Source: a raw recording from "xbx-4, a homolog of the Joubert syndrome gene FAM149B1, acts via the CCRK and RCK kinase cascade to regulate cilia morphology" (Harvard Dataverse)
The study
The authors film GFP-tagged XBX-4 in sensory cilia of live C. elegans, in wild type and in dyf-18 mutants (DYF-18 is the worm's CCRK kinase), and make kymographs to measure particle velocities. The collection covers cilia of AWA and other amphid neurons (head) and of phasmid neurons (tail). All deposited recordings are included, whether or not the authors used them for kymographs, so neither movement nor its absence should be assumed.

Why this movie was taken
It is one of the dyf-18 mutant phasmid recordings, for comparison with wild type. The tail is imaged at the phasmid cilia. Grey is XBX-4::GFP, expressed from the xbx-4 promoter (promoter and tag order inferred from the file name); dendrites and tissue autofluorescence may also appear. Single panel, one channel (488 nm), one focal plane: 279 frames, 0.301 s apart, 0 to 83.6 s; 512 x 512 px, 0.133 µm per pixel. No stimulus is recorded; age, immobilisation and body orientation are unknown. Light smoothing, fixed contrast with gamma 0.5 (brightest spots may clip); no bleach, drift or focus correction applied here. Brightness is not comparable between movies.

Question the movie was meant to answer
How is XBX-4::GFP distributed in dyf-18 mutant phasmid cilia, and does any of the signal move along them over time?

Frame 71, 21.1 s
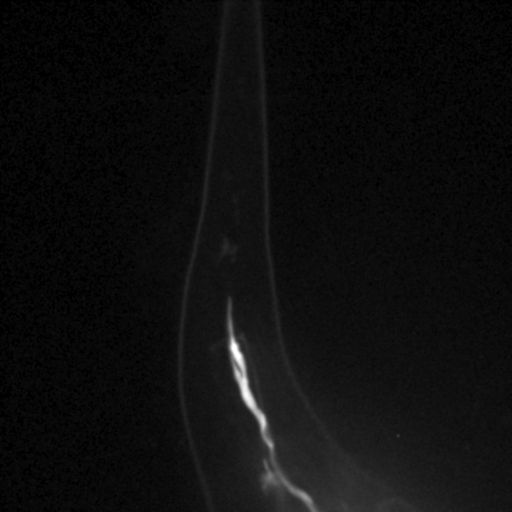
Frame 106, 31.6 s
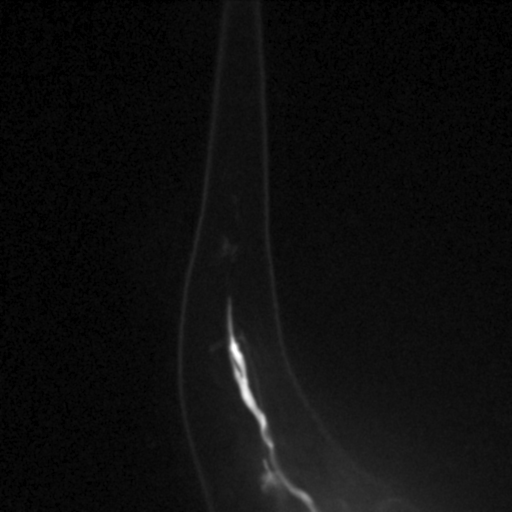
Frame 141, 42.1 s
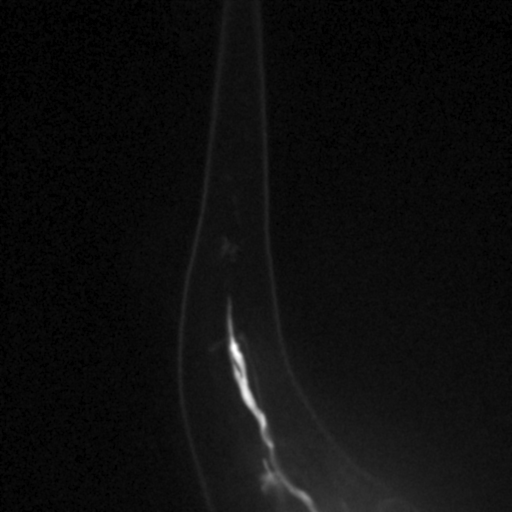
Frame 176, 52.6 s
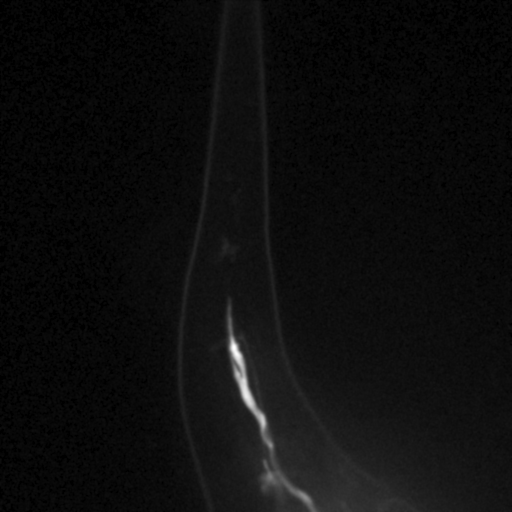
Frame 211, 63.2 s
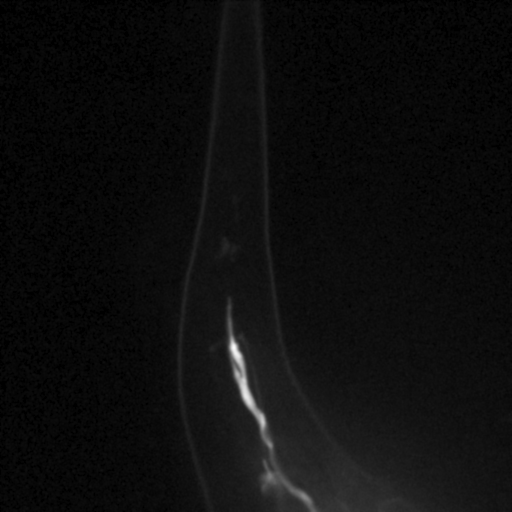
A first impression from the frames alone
XBX-4::GFP clusters creep tipward well below known IFT speeds. Per the notes, clusters cross the fixed extension at roughly 0.14 to 0.25 µm/s, the clearest from about 38 to 62 s. They stand about 5 to 25% above the local pool. The contact sheets are too coarse to confirm this by eye. Kinesin-II alone runs near 0.5 µm/s and wild-type distal trains are faster, so simply changing which IFT motor dominates would not explain it. Possible carriers (inference) are IFT trains slowed by loss of DYF-18 or a swelling of the process travelling along it. XBX-4 could also follow growing microtubule ends, since polymerisation in cells can run at tenths of a µm/s and CCRK/MAK kinases affect ciliary microtubules. Similar tracks in two other dyf-18 recordings, and none in two wild-type recordings, make a mutant effect plausible, but the sample is small.

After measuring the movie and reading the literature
Slow tipward XBX-4 movement in dyf-18 cilia
In tail cilia of four out of four filmed worms lacking the kinase DYF-18, some of the tagged protein XBX-4 creeps toward the tip, at about 0.13 to 0.22 micrometres per second in the best movie; two normal worms showed little of this (a weak hint in one), so the mutant link is likely but rests on few animals.

What is untested comes first. No IFT, motor, microtubule-end or membrane marker was filmed, and I could view only four dyf-18 and two wild-type animals. The carrier and the cause are therefore inferred.

What is seen: in the main movie, XBX-4::GFP fills the thick stretch and thins into a single extension, presumed distal cilium. Four of four visible tracks along it run to the tip, at 0.174, 0.215, 0.167 and 0.135 µm/s; the clearest covers 3.6 µm between about 40 and 61 s and stands 10-13% over the pool, 43% near the dim tip. Tests without hand-placed tracks agree on 0.18 µm/s tipward, with nothing comparable in the opposite direction, and slow-band asymmetry exceeds all 300 shuffles. The movement persists without drift correction and in both halves, and is missing from the dendrite and the bundle. This movie is neither frame-averaged nor motion-aligned, and drift is below 1 px, so processing is an unlikely source.

Across movies, slow tipward bias is significant in at least one cilium of 4 of 4 dyf-18 movies, but only in 4 of 7 cilia with one filter and 5 of 7 with another. The second cilium of 149 and the first of 167 fail; in 158 one cilium peaks faster, near 0.35 µm/s, and significant faster tipward signal coexists. In wild type 3 of 4 cilia show no slow bias, although injected 10% clusters would be detected; the fourth has a weak one (r 0.12, p 0.03-0.047). The claim that slow tracks are absent from wild type is therefore narrowed to weak or absent. P values are uncorrected. A genotype link is likely, not established, and "all movement is slow in the mutant" is wrong for 158.

The most economical account is that part of the XBX-4 pool rides slowed anterograde trains. DYF-18 acts upstream of DYF-5, and DYF-5 loss is titled as reducing kinesin-2 speed (reference; unread). The nearest paper I opened reports 0.1-0.35 µm/s for wild-type kinesin-II in phasmid cilia, but only across roughly the first micrometre; what would be new is persistence over about 3.6 µm in one dyf-18 cilium. An extended slow entry zone or animal condition remain live rivals. Microtubule-end tracking fits poorly with repeated waves and a fixed tip. No swelling shows in one track's profile, near resolution. In mammalian cells knocking down a related kinase raises speed, so the effect is not universal.

The source paper could not be read, but its deposit exists to supply these velocities. I therefore score this as a new case of a known kind, of modest interest. Needed: blinded kymographs of all recordings, and XBX-4 filmed with an IFT-B protein and OSM-3.

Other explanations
1. Ordinary transition-zone-like speed seen over a longer stretch (about 12%). Wild-type kinesin-II goes from about 0.1 to 0.35 µm/s across the transition zone, faster beyond about 1 µm. For: number matches; the weak wild-type slow signal in 203 also fits. Against: main tracks last up to 3.6 µm. Needs a transition-zone marker; not available.
2. Animal condition, expression, anaesthetic or focal plane rather than genotype (about 12%). 4 mutant and 2 wild-type animals only; age and immobilisation unknown; deposit includes discarded recordings. Needs more animals; five-movie limit used.
3. XBX-4 on growing microtubule ends (about 7%). For: plausible rate; pathway affects axonemal microtubules. Against: repeated waves, fixed tip. Needs an EB marker; not available.
4. Travelling membrane swelling (about 5%). Against: no change in T3 profile width (one event), but the process is near resolution. Needs a membrane marker; not available.
5. A slow density wave of unresolved faster trains (about 2%). Not separable here.
6. Drift, focus, bleaching or processing artefact (about 2%). Against: checks.

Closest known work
Nearest OPENED: PMC11043347, wild-type phasmid single-molecule imaging. Same: cilium type, kinesin-II speeds 0.1-0.35 µm/s. Differs: wild type, motors not XBX-4, slow speed confined to about the first µm. PMC9454703, review, opened: DYF-18/CCRK loss resembles RCK loss; microtubules more stable in AWA without DYF-18; no XBX-4 speed in the passages read. PMC9391949, opened: DYF-18 upstream of DYF-5; XBX-4 regulates DYF-18; no speeds in the passages read. PMC12237634, opened: DYF-5 in train turnaround and tubulin unloading. PMC3555793, opened: mammalian MOK knockdown raises anterograde speed, MRK knockdown has no effect; this goes against a universal slowing rule. PMC13126320, opened: xbx-4 behaviour, not transport speed. PMC11217292 and PMC11917482, opened: dyf-5, no matching speeds in the passages read.
NOT OPENED: Burghoorn 2007 PNAS (title: dyf-5 mutation reduces kinesin-2 speed) and Yi, Xie and Ou 2018 (MAK and CCRK homologues regulate kinesin-2 motility), seen only as references. PMC12086565 and PMC9407615 tried, unavailable.
Left as possibly new: the XBX-4 rate in dyf-18 phasmid cilia and its persistence over about 3.6 µm, unless the unread source paper gives them.

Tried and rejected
Linear-fit normalisation of the other movies was dominated by illumination steps; replaced by per-frame normalisation in step-free windows. Movie 167 cut before its jump of about 20 px.
My earlier statement that wild type carries directional signal at 0.5-0.9 µm/s is narrowed: the fast band is tipward in 2 of 4 wild-type cilia (5_1, 6_0; p=0.003), not in 5_0 (0.093) or 6_1 (0.757), and retrograde z is also high there (3-6), part of which may be nondirectional flicker.
Results against the reading: 2_1 lag peak at 0.07 µm/s with slow retrograde 0.17 against anterograde 0.16; 3_0 retrograde z=3.1 against slow anterograde 2.8; 4_0 slow retrograde p=0.027; some short windows near zero in 158 and 167; weak slow signal in wild-type 5_0. Fast 10% injections in 149 at 1.0 µm/s were not recovered (z<1), so fast movement cannot be ruled out there. P values are uncorrected for 11 cilia and two filters; the shuffle removes spatial correlation beyond 4 px.
Could processing make it? Main is unaveraged and unaligned per the record; 0.8 px symmetric smoothing and gamma cannot give one direction. Aliasing at 0.3 s cannot turn isolated trains into a 20 s track. 149 and 167 are 3-frame means and, like 202 and 203, inferred to be motion-aligned; residual misalignment could weaken or distort tracks there. 158 is unaveraged and unaligned. Choosing the window by eye affects main most.

